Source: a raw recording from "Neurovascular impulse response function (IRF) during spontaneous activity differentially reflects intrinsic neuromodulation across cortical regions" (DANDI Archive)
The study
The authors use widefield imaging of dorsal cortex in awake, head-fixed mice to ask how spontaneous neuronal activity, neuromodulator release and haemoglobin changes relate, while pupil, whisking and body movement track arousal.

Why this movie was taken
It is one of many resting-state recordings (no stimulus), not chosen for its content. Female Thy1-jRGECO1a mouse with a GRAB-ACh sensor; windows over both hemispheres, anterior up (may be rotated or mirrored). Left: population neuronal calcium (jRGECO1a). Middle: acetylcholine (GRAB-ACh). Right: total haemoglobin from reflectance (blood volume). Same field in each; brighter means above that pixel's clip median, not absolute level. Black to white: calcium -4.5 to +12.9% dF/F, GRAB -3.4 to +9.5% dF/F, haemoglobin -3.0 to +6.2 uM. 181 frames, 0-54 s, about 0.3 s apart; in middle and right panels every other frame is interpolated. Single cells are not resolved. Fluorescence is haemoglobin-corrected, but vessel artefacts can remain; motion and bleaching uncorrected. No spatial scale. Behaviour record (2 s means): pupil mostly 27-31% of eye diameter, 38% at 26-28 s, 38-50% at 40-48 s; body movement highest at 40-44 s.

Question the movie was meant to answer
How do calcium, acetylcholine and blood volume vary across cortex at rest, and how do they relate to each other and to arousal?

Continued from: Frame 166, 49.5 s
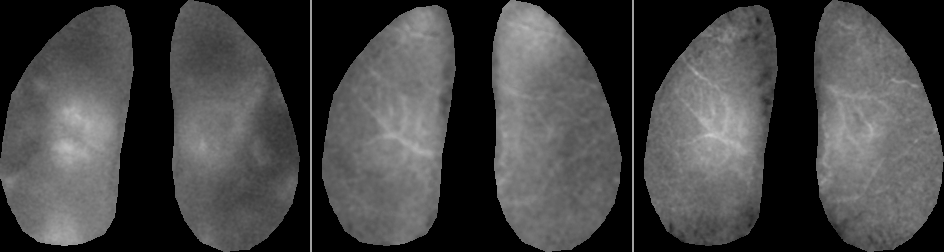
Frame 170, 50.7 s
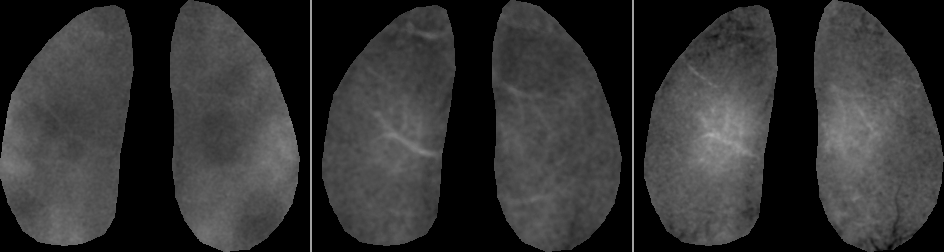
Central neurons reach the peak of this second burst on both sides and then fall silent together, while blood volume peaks with them and lingers over the same tissue. The hemisphere that had dipped overtakes its partner at 49.8 s in central and lateral foci, but the partner is still nearly as active, so the lead shifts between sides rather than the two taking turns. Firing collapses on both by 50.1-50.4 s, leaving posteromedial patches. By 50.7 s lateral margins are active around quiet central cortex, probably through local inhibition or lost synaptic drive centrally.

Blood volume peaks at 49.8 s, about 0.9 s after central firing began at 48.9 s, in a cortex-wide rise that is largest over both central territories and greatest over the more sustained side. By 50.4-50.7 s it is falling everywhere, yet central tissue remains 1-2 uM above the rest of cortex. This location fits functional dilation reaching capillaries, but part of the central excess was already present at 48.6 s, left from the larger event. The midline-draining vein stays filled too, as expected downstream.

Acetylcholine also peaks near 49.8 s, then falls quickly, most frontomedially. It falls faster than central blood volume, so waning basal forebrain release is likely, although the shared cortex-wide rise and fall means haemoglobin error may exaggerate both phases.

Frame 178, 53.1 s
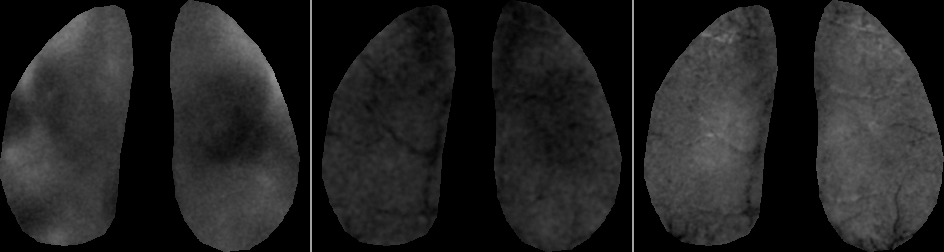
Acetylcholine drains to a cortex-wide low as neurons in the former burst territories fall silent and the margins take over. Lateral calcium drops by 51.6 s, most in one hemisphere, and anterolateral patches fire on both sides at 51.9 s. By 52.8 s central cortex is deeply low on both sides while one lateral margin fires strongly, its partner more weakly. At 53.1 s that activity has shifted anteriorly along the margin, and the central silence persists mainly beside it. Local inhibition or withdrawn synaptic drive probably maintains it.

Acetylcholine dips by 51.6 s, recovers slightly, then is low nearly everywhere by 53.1 s. Frontal blood volume recovers meanwhile, so the blood deficit I suspected in the last note is not the main cause; waning basal forebrain release is likelier. The lateral dip at 51.6 s mirrors calcium, however, so optical crosstalk is possible there.

Central blood volume stays raised until about 52.2 s, then evens out, outlasting the firing by some 2 s, as functional dilation would.

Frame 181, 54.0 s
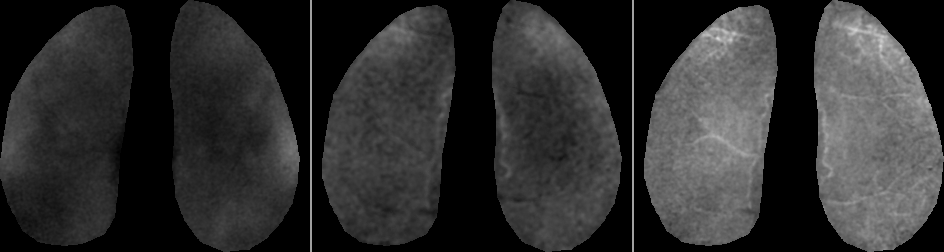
Cortical neurons break the central silence with one brief medial burst, then quieten again, while acetylcholine begins to recover. At 53.4 s paired central-medial territories fire moderately on both sides, and the silence in the more suppressed hemisphere shrinks to an oblique lateral band. Calcium is below median almost everywhere by 53.7 s; at 54.0 s mainly the lateral margins fire, more strongly on one side. Shared callosal or thalamic drive probably switches on only briefly.

Acetylcholine rises from its low, most in anterior cortex, suggesting renewed basal forebrain release. Frontal vessels also gain blood, so residual haemoglobin error may contribute. One central territory stays low in acetylcholine over quiet neurons, where reduced release and crosstalk are both possible.

Midline and joining vessels lose blood at 53.4 s and exceed median by 54.0 s, repeating earlier drops during broad firing. So fast a reversal favours venous pressure or motion over functional dilation. Blood volume is modestly raised across the tissue, with no surge matching the medial burst yet.

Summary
At rest, cortical neurons alternate between brief synchronous firing and silence, while acetylcholine swings over about a second, most in frontomedial cortex, probably set by basal forebrain axons. From 0 to 38 s, calcium patches form and vanish within about a second, often at mirrored sites, as callosal or shared thalamic drive could produce. Frontomedial acetylcholine peaks come with bilateral central firing (4.2, 13.2-13.8, 17.1, 20.4, 22.8, 25.2, 31.2 s), but strong lateral bursts at 10.2 and 19.2 s occur while it is low.

Central neurons burst at 26.1 s with acetylcholine already high, near the first pupil widening, and one arterial tree fills briefly afterwards. The largest event spans 39-45 s. Draining veins lose blood at 39.0 s, acetylcholine and central calcium surge by 39.6 s, and central, probably sensorimotor, neurons saturate from 40.5 s in repeated bursts through the recorded movement peak. Arteries fill from 40.5 s and tissue blood volume plateaus at about 42.6-44.4 s. Firing and acetylcholine then fall while the pupil is still wide, and central tissue stays blood-filled longest. A smaller event peaks at 49.8 s. Acetylcholine is low by 53.1 s and begins recovering at 54.0 s.

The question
The movie answers this partly. Calcium varies fastest and most locally; acetylcholine is broader and strongest frontomedially; blood volume at rest moves mostly as cortex-wide swings of 1-2 uM and becomes local after intense central firing. Coupling of calcium with acetylcholine depends on territory: before 38.4 s frontomedial acetylcholine correlates at about 0.7 with central calcium and near zero with lateral calcium. A central link also appears in another recording from this mouse, and more weakly in a second mouse. It is not obligatory: the central bursts at 34.2, 46.5 and 53.4 s bring no surge. Outside frontomedial cortex acetylcholine also follows blood volume without delay, so haemoglobin error limits its reading there. Tissue blood volume trails the onset of saturated firing by about 1.5 s in the large event and reaches its peak 0.9 s after firing begins in the smaller one; weaker central bursts are followed by only about 0.5 uM. The largest joint event coincides with movement and pupil widening. That is only one or two arousal episodes, with half the acetylcholine and blood-volume frames interpolated, clipped peaks, vessel artefacts and motion, so causes and exact lags remain open.

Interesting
1. Midline and joining veins lose blood within a second, mostly with central bursts (4.2, 13.2, 20.4, 25.8, 34.2, 53.4 s), but at 39.0 s before firing rises and at 32.4 s without it. Draining veins also lose haemoglobin early in running mice (PMC11931294), so small movements may lower venous volume or shift the brain. The recurrence is fairly certain, the cause is not. Motion registration, separate oxy- and deoxyhaemoglobin and fast movement records would help.

2. Branching arteries gain blood before the tissue, some outside the firing foci (40.5-43.8 s), the same tree having filled briefly at 27.0 s. Tissue and a draining vein stay filled after the arteries fade (45.9-48 s). Conducted endothelial dilation followed by slow capillary and venous emptying could explain this. I am moderately confident. Two-photon vessel diameters and focal optogenetic activation without movement would test it.

3. Mirrored territories can uncouple: lateral patches fire first on one side, then the other (8.7-9.0 s), foci become one-sided at 33.3 s, and the stronger side switches at 49.5-49.8 s. Callosal or thalamic drive may start bursts while local inhibition ends them. Confidence in the pattern is moderate, in the mechanism low. Silencing callosal axons or imaging interneurons could separate these roles.

